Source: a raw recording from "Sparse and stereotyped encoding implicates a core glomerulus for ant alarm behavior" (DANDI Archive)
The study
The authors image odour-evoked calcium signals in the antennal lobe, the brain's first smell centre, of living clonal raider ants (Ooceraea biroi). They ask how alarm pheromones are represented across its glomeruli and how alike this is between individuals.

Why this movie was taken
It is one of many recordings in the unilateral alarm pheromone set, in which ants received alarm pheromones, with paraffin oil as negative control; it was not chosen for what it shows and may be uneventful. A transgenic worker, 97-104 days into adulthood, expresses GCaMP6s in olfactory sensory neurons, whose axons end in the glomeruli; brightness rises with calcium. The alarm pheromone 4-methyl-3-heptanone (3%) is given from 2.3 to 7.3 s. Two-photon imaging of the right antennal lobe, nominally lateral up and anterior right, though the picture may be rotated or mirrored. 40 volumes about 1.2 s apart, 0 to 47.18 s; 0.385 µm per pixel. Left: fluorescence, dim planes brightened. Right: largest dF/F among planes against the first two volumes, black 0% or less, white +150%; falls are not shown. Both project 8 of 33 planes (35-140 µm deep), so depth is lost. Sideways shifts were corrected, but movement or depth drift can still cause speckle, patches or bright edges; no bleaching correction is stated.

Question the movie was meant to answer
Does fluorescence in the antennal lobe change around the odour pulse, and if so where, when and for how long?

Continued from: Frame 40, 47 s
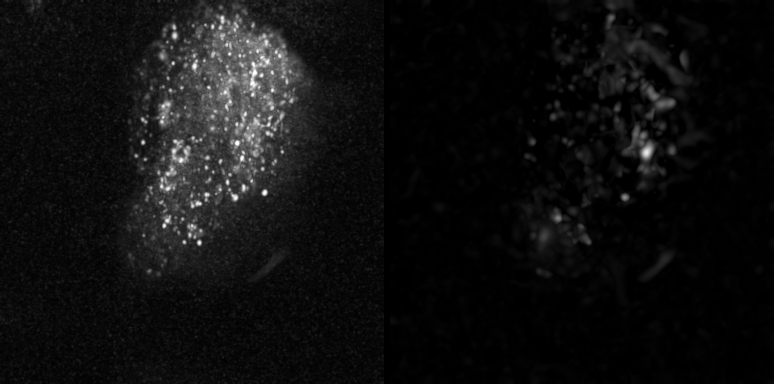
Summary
In the ant's antennal lobe, olfactory sensory axons deliver odour information to glomeruli. Spikes admit calcium into their terminals, so GCaMP6s reports input to the lobe. The lobe began quiet at 0 s, with indicator concentrated in many bright puncta. Around odour onset at 2.4 s, speckle spread across the lobe, probably from a depth shift, and one mid-lobe patch with an adjoining bar appeared. The patch reached the map's +150% ceiling near 4 s, fell at 5 s, and was back at the ceiling by 7 s as the pulse ended. It then swung with the lobe's movement, saturating near 11, 15 and 18 s. The bar was steadier: it climbed from about +38% at 5 s to +92% at 11 s, held near +80% to 15 s, then declined to about +17% by 27 s, when the patch was at baseline. After about 30 s the lobe settled further from its baseline position, and the core rebounded with a bright neighbour, saturating at 45 s without new odour. By 47 s the core had gone and the neighbour was bright.

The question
Fluorescence probably did change in response to the pulse, in a sparse mid-lobe site of patch plus bar, with a weaker candidate in the lower lobe. The rise began at 2.4 to 4 s, was strong by 7 s, lasted until about 15 s, and had mostly gone by 25 to 27 s. Movement alone does not easily explain it: in volumes about equally close to the baseline position, the patch and bar were at +35-40% at 5 s but 0 and +17% at 27 s. In another recording of this ant with the same stimulus, a patch and bar of the same shape brightened at the same place, and the bar had nearly returned to baseline by about 30 s. The signal outlasts the pulse, perhaps through lingering odour or continued firing. Its size is uncertain, because depth alone can light the core, as at 31 and 45 s, and no paraffin oil recording was compared. No widespread rise filled the lobe, in keeping with sparse alarm pheromone responses reported in this species (PMC11265976); falls are hidden by the map.

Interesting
First, the mid-lobe core and a spot about 10 µm away trade brightness, especially from 38 to 47 s. They are probably two structures at different depths; alternating spontaneous firing is less likely. Similar branching fragments and a hook appear in this ant's 4-methyl-3-heptanol recording, from early on, which fits a recurring displaced position. Depth-registered full stacks with a calcium-insensitive red marker would separate these, and paraffin oil trials would test odour tuning.

Second, the lobe seems to move repeatedly throughout the recording. Haemolymph pumping or muscle activity might drive this; I am fairly confident of the movement, not its cause. Faster imaging alongside video of the body and mouthparts could reveal a shared rhythm, and still slower volumes would miss it.

Third, GCaMP6s is strongly punctate within the axons, here and in other ants of similar age. The puncta could be axonal swellings, clumped indicator or degradative vesicles accumulating with age; I am unsure which. Comparing young and old workers, with synaptic and lysosomal staining and a membrane-bound fluorophore, would distinguish them.

